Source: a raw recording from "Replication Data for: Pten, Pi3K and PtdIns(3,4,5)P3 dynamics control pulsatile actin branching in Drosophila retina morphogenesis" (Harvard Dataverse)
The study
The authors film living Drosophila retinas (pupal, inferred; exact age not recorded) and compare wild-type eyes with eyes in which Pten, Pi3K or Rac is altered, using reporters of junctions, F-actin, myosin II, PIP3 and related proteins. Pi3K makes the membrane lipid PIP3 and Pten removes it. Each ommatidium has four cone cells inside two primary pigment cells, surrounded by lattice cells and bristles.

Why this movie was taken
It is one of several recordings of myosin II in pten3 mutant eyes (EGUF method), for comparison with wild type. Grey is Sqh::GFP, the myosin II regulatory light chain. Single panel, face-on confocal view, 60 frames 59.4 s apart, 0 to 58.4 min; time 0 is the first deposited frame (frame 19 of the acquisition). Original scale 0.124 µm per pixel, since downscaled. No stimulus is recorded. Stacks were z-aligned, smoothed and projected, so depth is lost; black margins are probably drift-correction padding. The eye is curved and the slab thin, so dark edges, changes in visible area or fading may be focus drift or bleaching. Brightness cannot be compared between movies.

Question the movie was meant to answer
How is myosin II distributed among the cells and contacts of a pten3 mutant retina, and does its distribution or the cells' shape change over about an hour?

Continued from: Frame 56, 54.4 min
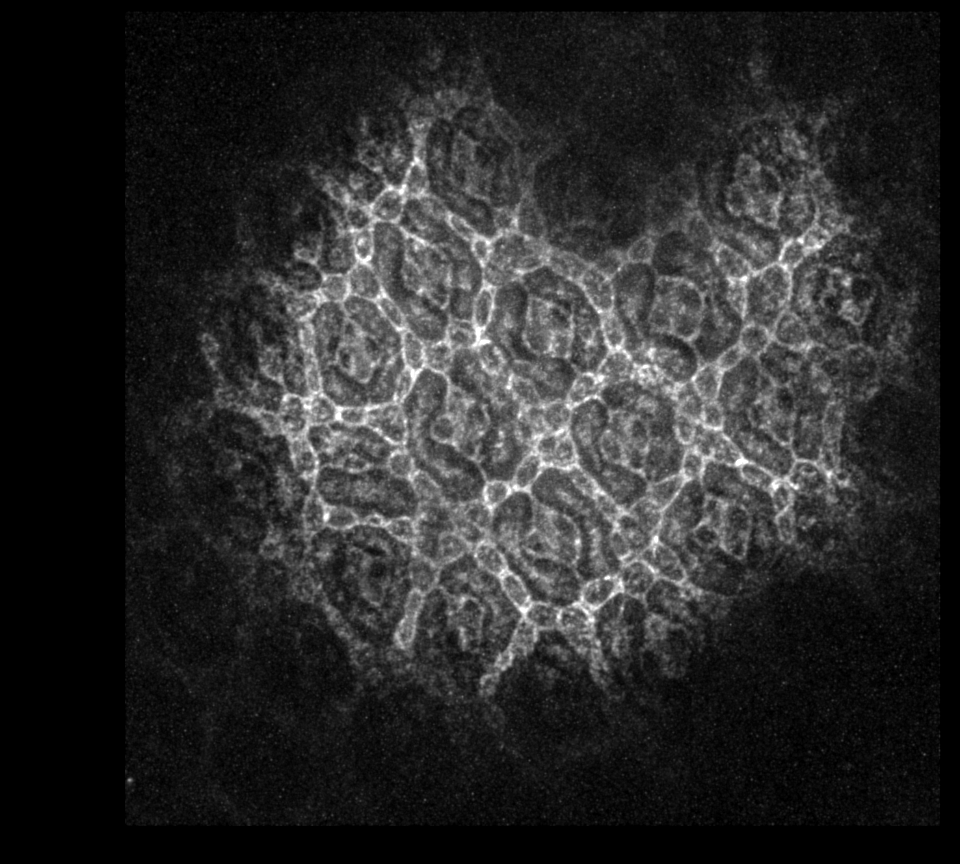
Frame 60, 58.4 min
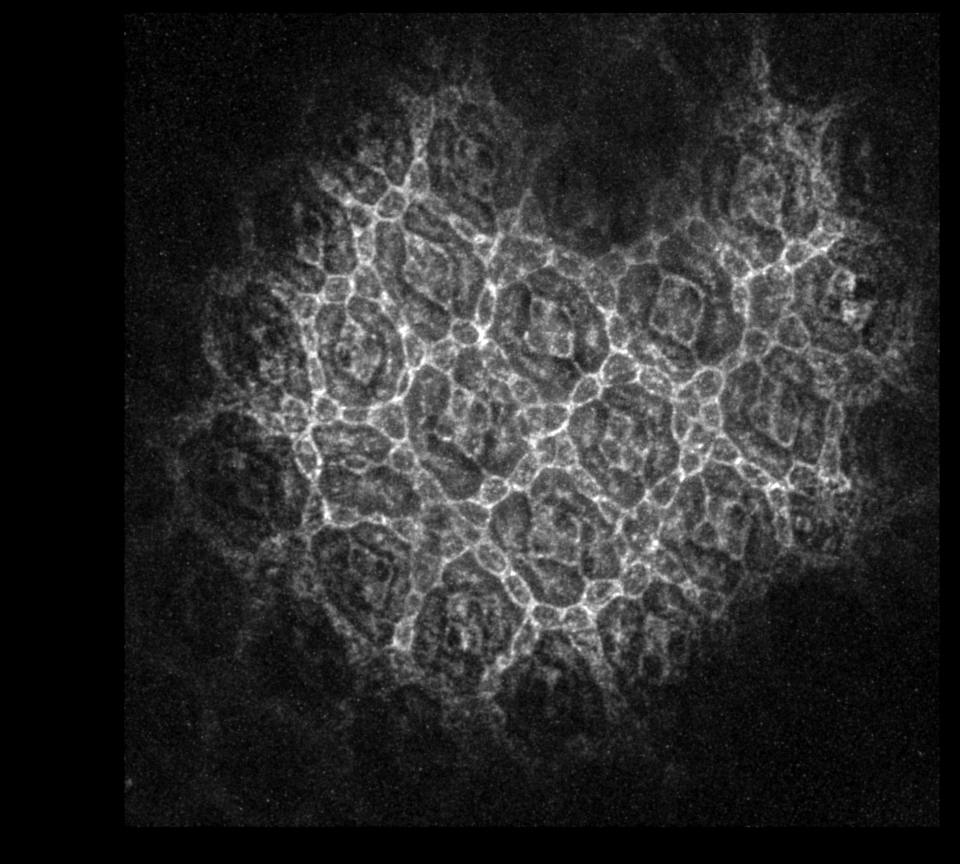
The pten3 lattice is still pulsing when the recording ends. At lower left, the dense contact at the end of the lattice chain disperses by about 55 to 56 min and is dense again by 58.4 min, an unloading and reloading within some three minutes. The small lattice cell further along remains a tiny myosin-lined ring and its larger neighbour stays open. To the right of the central-left ommatidium, myosin extends from a dense vertex into a curved contact, probably as contraction spreads along that edge. Several peripheral contacts brighten together in the last frame, so a focus shift may exaggerate the newest changes.

The speckled patch between the upper-right and lower central ommatidia disperses within one to two minutes. Rounded, border-lined lattice cells stand there instead, consistent with a brief medial-apical pool. Above the central-left ommatidium, the vertex remains dense, peaking at about 56.4 min.

Over the hour, myosin stays richest in the lattice. Spacing between neighbouring ommatidia near the centre changes by no more than about 4%, so pulsing produces no clear net contraction, although a few single lattice cells end smaller. No lasting neighbour exchange is clear, but faint contacts in crowded clusters are hard to follow. Whether these pulses differ from wild type needs age-matched movies.

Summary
The pupal retina tiles ommatidia, each with cone cells inside primary pigment cells, separated by lattice cells whose junctions myosin II can shorten. From 0 min, the pten3 lattice carries the densest myosin, especially at vertices and some short contacts. Cone-cell clusters carry moderate, patchy myosin, and much of the primary pigment cells' apical area carries less.

Individual contacts load and unload myosin out of phase. The left-hand chain's border with a primary pigment cell becomes a myosin-rich line by 6.9 min, near 17 to 18 min, around 25 min and at 33.7 to 35.6 min, easing between. The small oval lattice cell beside it stays open all hour. Elsewhere cells do change shape. Below the central-left ommatidium, one lattice cell narrows by 49.5 min and rounds up by 54.4 min, while another elongates as its dense border loses myosin at 44 to 47 min. In the lower-left chain a small cell shrinks to a tiny ring between about 43 and 55 min. Actomyosin contraction opposed by protrusion or elastic recoil probably drives these changes, though squeezing by neighbours could contribute. Ommatidia keep their arrangement through 58.4 min.

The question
The movie answers this partly. Myosin II is richest in lattice contacts and vertices throughout (0.0, 34.6 and 58.4 min). Contact myosin changes reversibly within minutes, and some lattice cells change shape over several minutes (44 to 54 min). Ommatidial spacing near the centre changes by no more than about 4%, so there is no clear net contraction. No lasting neighbour exchange is clear, though faint contacts in crowded clusters are hard to follow. Cone-cell and primary pigment cell changes are less certain because focus shifts alter their appearance, and the left edge gradually leaves the slab.

Two wild-type recordings of this reporter also show lattice-rich, changing myosin, in regular ommatidia with a more orderly lattice. The local myosin pattern is about as altered after some 16 min in three pten3 recordings as in wild type (correlation 0.50 to 0.64 against 0.59 to 0.72), so no clear difference in tempo appears. The irregular packing fits Pten loss, but ages are unrecorded. PIP3, actin and tension are not reported here.

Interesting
1. The vertex above the central-left ommatidium is dense early, loses much of its myosin at about 31 to 39 min, then rebuilds and stays at its densest from about 43 min. The oval lattice cell above it ends roughly a fifth narrower. Vertices may regulate myosin more slowly than edges. Confidence is moderate; laser ablation and Sqh::GFP photobleaching at vertices and edges would test this.

2. Myosin on a border need not shrink the cell beside it: the left-hand oval cell widens by roughly a quarter while its border with the pigment cell is at its most myosin-rich (33.7 to 35.6 min). Cell area may depend on protrusion or on opposing borders as well. Confidence is moderate; imaging Sqh with F-actin or a Rac activity reporter, then inhibiting Arp2/3, would test this.

3. A unit left of centre shows two broad stacked cells with only one small myosin-lined profile between them, and no clear four-cone cluster, through the hour. It could be mispatterned, or its cone cells could lie outside the slab. Confidence is low; full-depth junction stacks with cone and pigment cell markers, counted in age-matched wild-type and pten3 eyes, would distinguish these.

